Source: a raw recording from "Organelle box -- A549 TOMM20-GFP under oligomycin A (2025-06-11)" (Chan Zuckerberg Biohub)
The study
Live, uninfected A549 human lung adenocarcinoma cells, GFP-tagged at the endogenous TOMM20, received oligomycin A (0.5 or 5 µM), which blocks mitochondrial ATP synthase, or DMSO vehicle, 3 h or 21 h before the first frame. Each of the six conditions has nine fields in one well; fields may overlap and are not independent replicates.

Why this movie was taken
It is one field of the 5 µM, 21 h condition, in a collection pairing an organelle marker with brightfield and nuclei across doses and treatment times. It was not chosen for what it shows and may be uneventful. Top left: TOMM20-GFP (mitochondrial outer membrane). Top right: brightfield, one plane. Bottom left: nuclear stain. Bottom right: merge, GFP green, nuclei magenta. Spinning-disk confocal, 0.349 µm per pixel. Only 3 frames, at 21, 22 and 23 h after treatment, so cells can move, divide or detach unseen between them. GFP is a maximum projection that may not span the whole cell depth. Contrast is fixed, gamma 0.7; the brightest parts can saturate. Bleaching, drift and focus are uncorrected. There is no pre-treatment frame.

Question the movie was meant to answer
What do the mitochondrial network, nuclei and cell shape look like at 21 to 23 h in 5 µM oligomycin A, and does anything change between frames?

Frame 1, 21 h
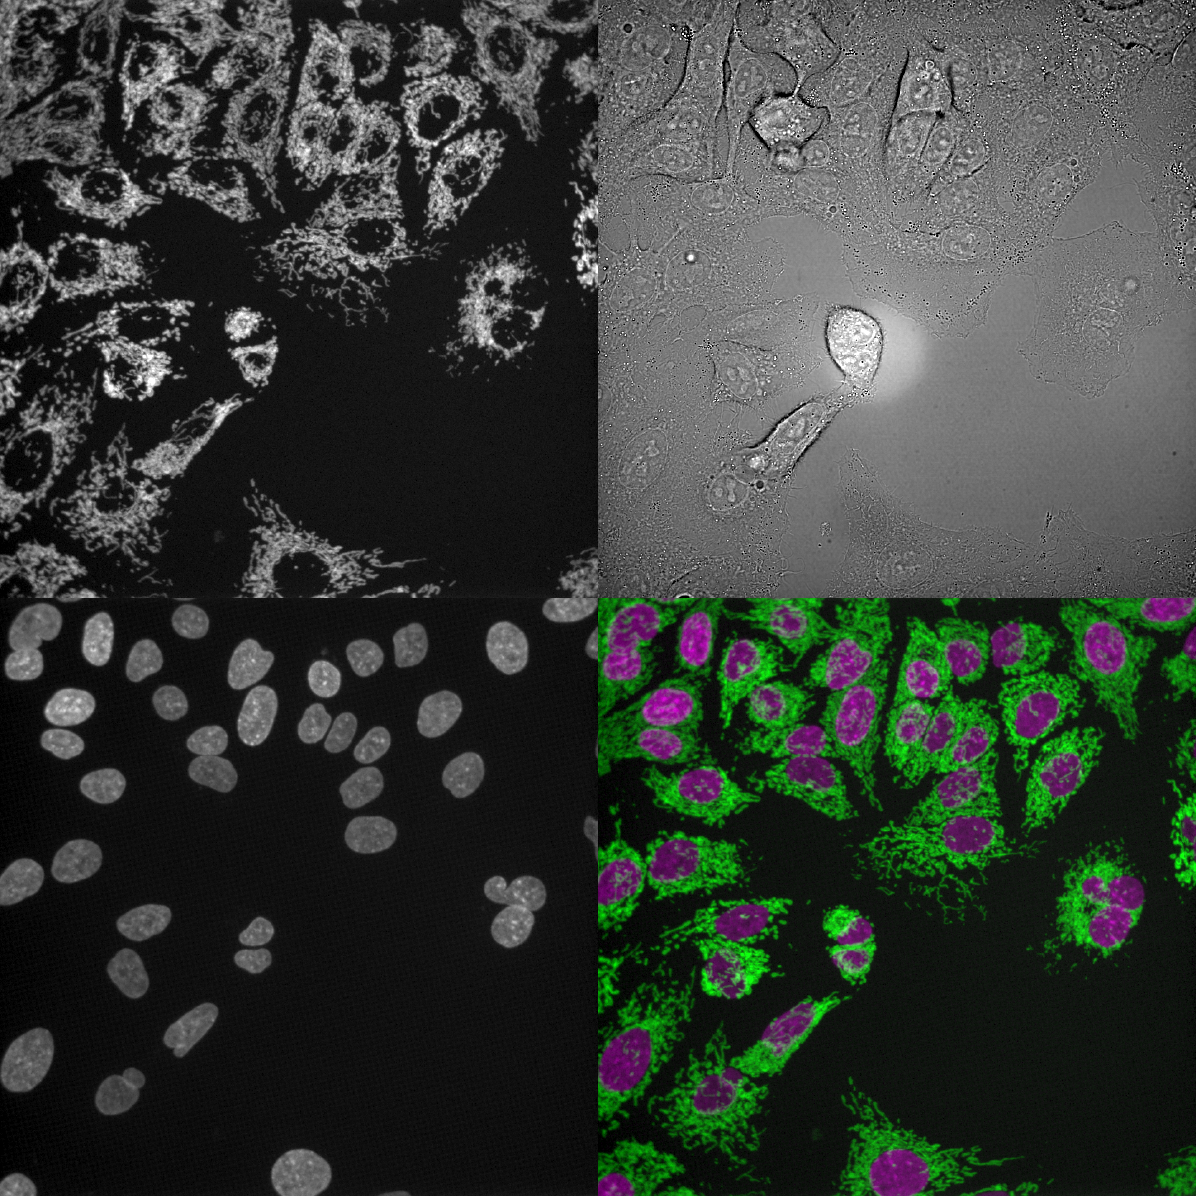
These A549 lung cancer cells carry GFP on TOMM20, a receptor of the outer-membrane protein import complex, so the signal shows where mitochondria are and what shape they take, not their membrane potential or ATP output. Normally the respiratory chain pumps protons out of the matrix, and ATP synthase makes ATP as they flow back. Oligomycin blocks that return path, which slows respiration and, in fibroblasts, raises membrane potential [PMC11089353], and leaves cells dependent on glycolysis, which many cancer cells run strongly. In other cells, energy stress can activate AMPK and DRP1-driven fission, so the movie asks how the network looks after a long block.

At 21 h most cells remain attached and spread, with smooth oval nuclei, so the population has not collapsed. Tubules are still common: many cells pack them with short rods around the nucleus, and spread or elongated cells send long, in places branched, tubules toward their edges. A vehicle field at the same time shows a similar mix, so a day of ATP synthase block has left no obvious extra fragmentation. Two small, closely apposed cells are rounded and refractile, with a mitochondria-free band between them; they are possibly recent daughters, though stress rounding is an alternative. One flat cell holds several nuclei or nuclear lobes, suggesting an earlier division error.

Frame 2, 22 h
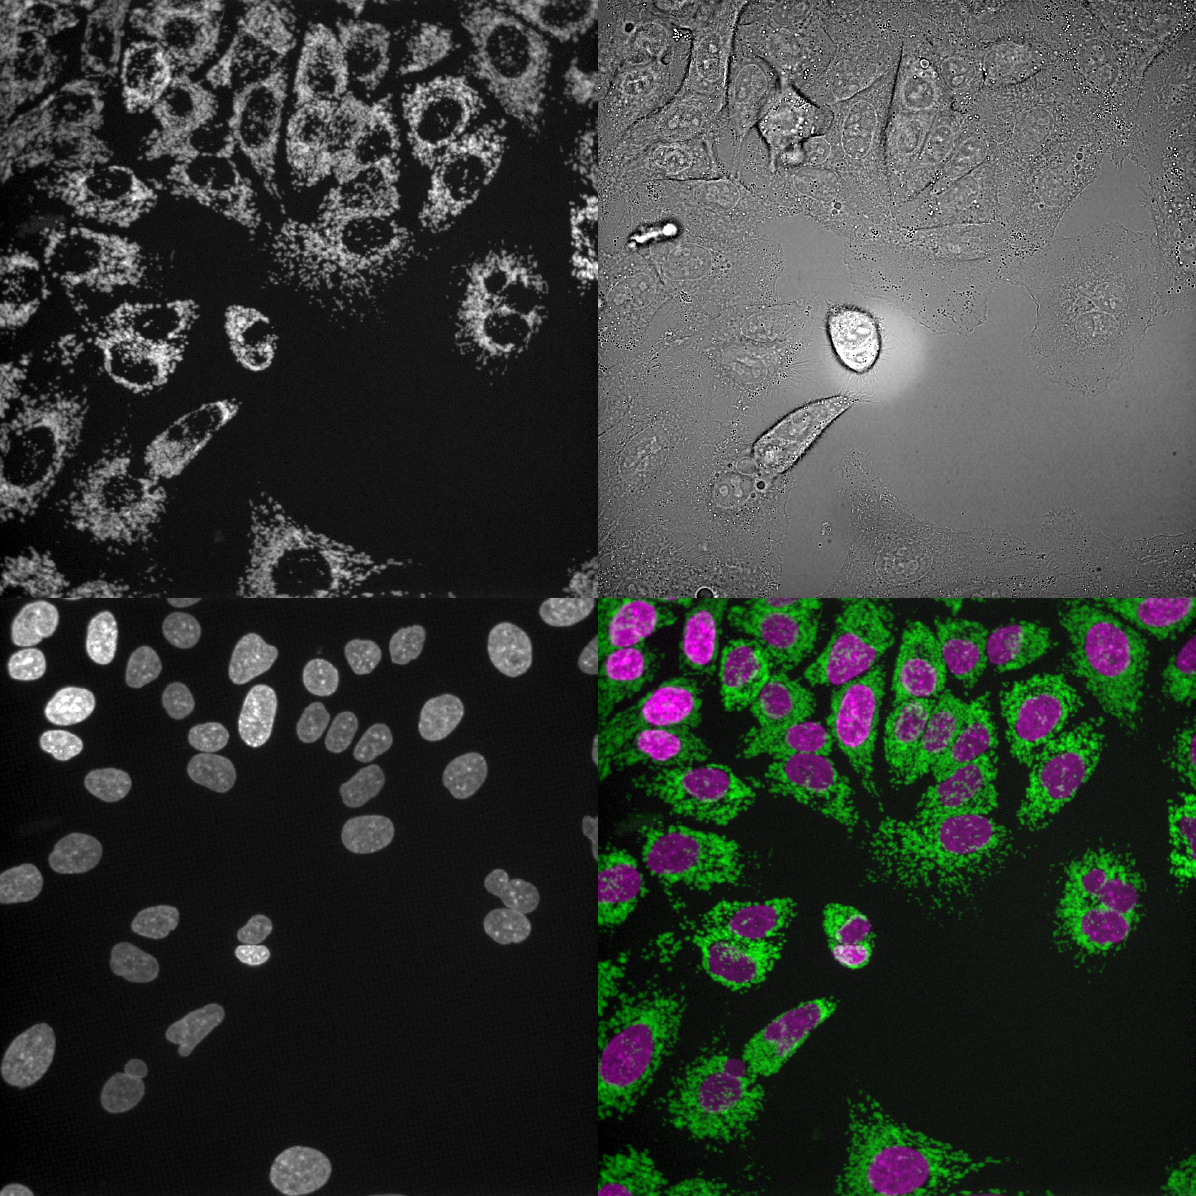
Over this hour the mitochondrial network breaks up in nearly every cell, including spread cells at the open edge, whose long tubules are now mostly separate short rods and dots. Individual pieces and nuclear edges remain resolved, so defocus alone is unlikely. Fission is probably outpacing fusion, through DRP1 constriction, OMA1 cleavage of the fusion protein OPA1, or both. Vehicle fields also lose long tubules between their first and second frames, though some of their cells keep more of them, so oligomycin is not required. A stress shared by all wells, perhaps imaging light or stage conditions, is the likelier trigger.

Most cells stay spread, but retraction has begun locally. The compact pair shrinks and leaves a fringe of probable retraction fibres, and the neighbouring elongated cell draws its tip back, its mitochondria withdrawing about 3 µm. About a fifth of nuclei stain at least half again more strongly without clear shrinkage, which fits dye uptake or reduced efflux better than condensation. Such early brightening is rarer in vehicle fields, so the drug may lower dye clearance.

One nucleus of the pair is now much brighter than the other. Mitochondria run along one side of both nuclei, but a curved boundary still lies between them, so two apposed cells remain likelier than one binucleate cell.

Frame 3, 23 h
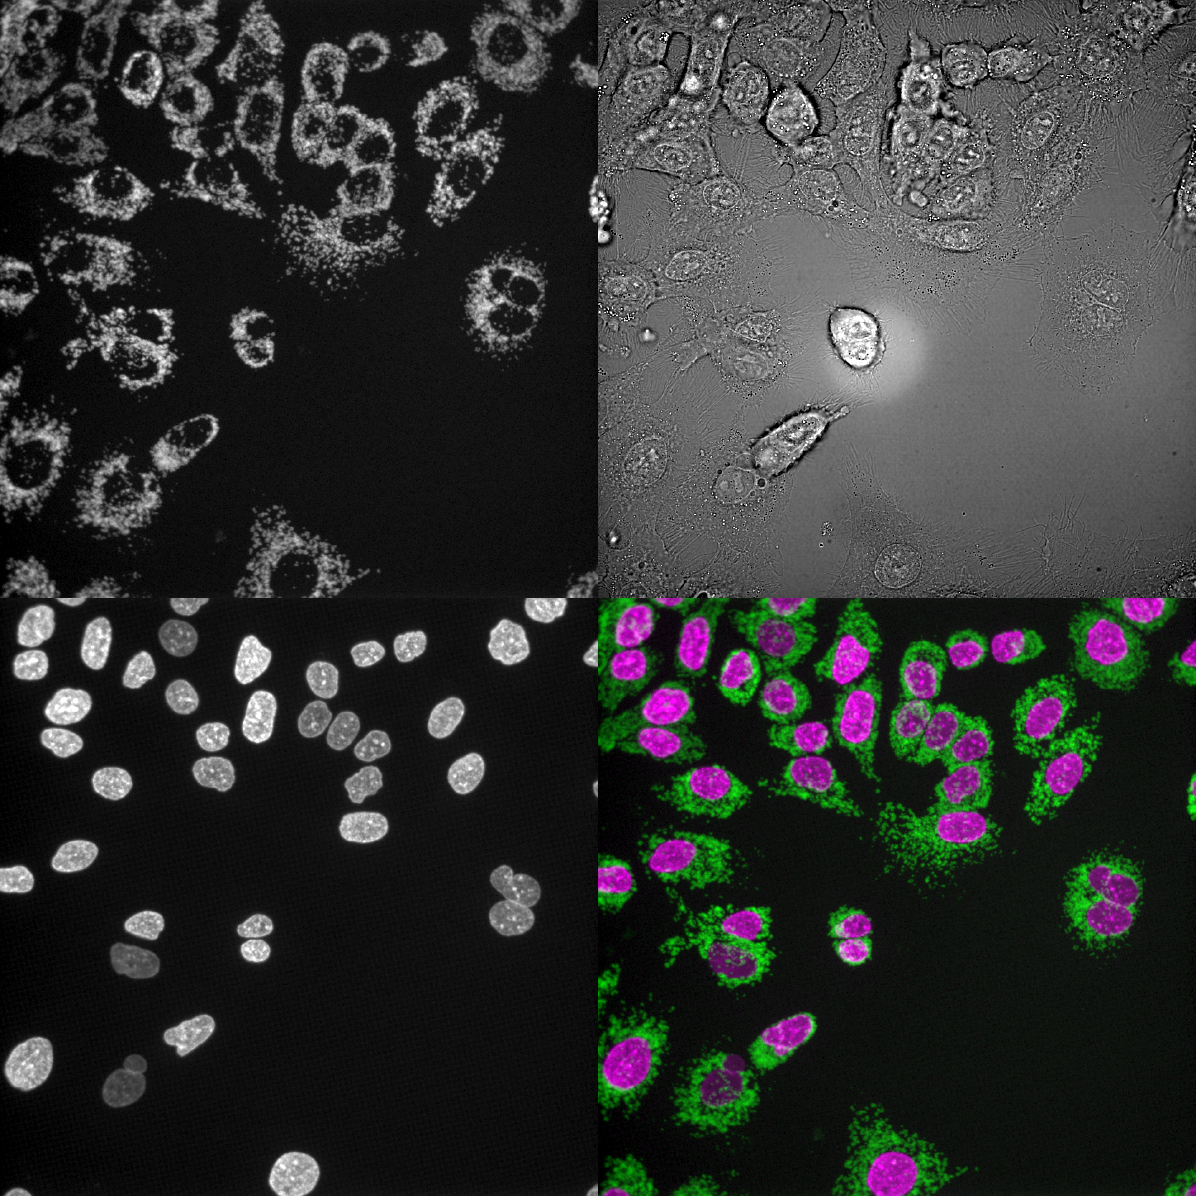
The cells now pull in their margins widely while their mitochondria stay fragmented; the area the mitochondria occupy falls by roughly 30% in this hour. Fine strands, probably retraction fibres left at old adhesion sites, radiate across newly vacated substrate, gaps open between neighbours in the crowded group, whose edges turn rough with bleb-like bulges, and mitochondria withdraw about 10 µm further from the tip of the elongated cell. Contraction or weakened adhesion under stress would do this. Vehicle cells also contract by their third frame, mildly in the 21 h series field and strongly in the 3 h one, so the ATP synthase block is not needed, though it may worsen the response. With no sign of the network recovering, the break-up looks sustained rather than a brief fluctuation.

Most nuclei stain much more strongly, typically about twice their 21 h level, and nearly half have lost more than 15% of their area, some becoming angular or crinkled. Total stain per nucleus also rises, so compaction alone does not explain it; dye entry or failing, ATP-dependent efflux probably adds. Yet the multinucleate cell and a few others stay dim despite fragmented mitochondria, so the two changes are not tightly coupled. I see no clear nuclear fragmentation: the cells are stressed, but death is not shown.

A narrow mitochondria-free gap and a boundary in brightfield separate the compact pair's nuclei, which fits two apposed cells.

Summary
In A549 cells, the respiratory chain pumps protons out of the mitochondrial matrix and ATP synthase uses their return to make ATP. Oligomycin blocks that return, so the cells must lean on glycolysis, while fission and fusion set the network's shape. At 21 h, most cells were spread, with tubules and short rods around the nucleus and long tubules reaching toward the edges of many spread cells. By 22 h, the network was in short rods and dots in nearly every cell; most cells remained spread, but the compact pair and its elongated neighbour had begun to retract, and about a fifth of nuclei stained more strongly. By 23 h, mitochondria were still fragmented, many cells had contracted and left probable retraction fibres, and most nuclei stained about twice as strongly as at 21 h, nearly half of them clearly smaller. So mitochondrial break-up was seen before widespread retraction and nuclear change. That order suggests progressive stress, probably involving a shift toward fission, but does not show that fragmentation caused the later changes. Vehicle fields followed the same general course, so oligomycin is not required for it. Cell death was not shown.

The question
The movie answers the descriptive question clearly. The 21 h frame shows a mixed network with many tubules, mostly smooth oval nuclei and spread cells; 22 h adds near-universal fragmentation; 23 h adds widespread retraction, stronger nuclear stain and nuclear shrinkage. The vehicle comparison changes what this means. At the first frame, the 21 h vehicle field has a similarly mixed network, so 21 h of 5 µM oligomycin leaves no obvious extra fragmentation. Over the next two frames, vehicle cells at 3 h and 21 h also lose tubules, contract and gain nuclear stain. A stress common to all wells, such as repeated illumination or stage conditions, is therefore the likelier trigger; near-UV light harms other cell lines at low doses [PMC12738901], but light doses are not given here. The drug may still make the response earlier or stronger: nuclear brightening at the second frame is commoner in the three 21 h treated fields than in the two vehicle ones. With one well per condition this is only suggestive. Treated and vehicle wells first imaged at 23 h would separate drug from imaging. TOMM20 reports neither membrane potential nor ATP.

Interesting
First, a 5 µM field in the 3 h series already has a network of short pieces in its first frame, more broken up than vehicle at 3 h or the 5 µM fields at 21 h. Blocking ATP synthase is reported to induce fragmentation in fibroblasts [PMC11089353], so A549 cells may fragment early and then partly rebuild their network. Single-well differences could mimic this; first-frame-only imaging at several times after treatment would test it.

Second, nuclear staining rises cell by cell, earliest in several already brighter nuclei of the crowded group and one nucleus of the compact pair. Nuclei are also brighter at the first frame than in the vehicle fields. Failing ATP-dependent dye efflux is plausible, but only about 6% of A549 cells formed the strongly dye-excluding, ABCG2-rich side population in one study [PMC6000669], and vehicle nuclei brighten too, so leakier membranes and compaction must be considered. Confidence is low, as the dye is unnamed. An ABCG2 inhibitor and an impermeant dye would help. In the pair, unequal staining across a visible boundary favours two cells; a plasma-membrane marker would decide.

Third, the multinucleate cell and a cell whose nucleus has an attached round body about 8 µm wide, large for a micronucleus and possibly a nuclear lobe, both stay dim and spread at 23 h. Abnormal division may leave cells that resist this stress, but two cells could be chance, and some normal-looking nuclei also stay dim. Scoring nuclear abnormality against later staining and survival across all fields would test this.

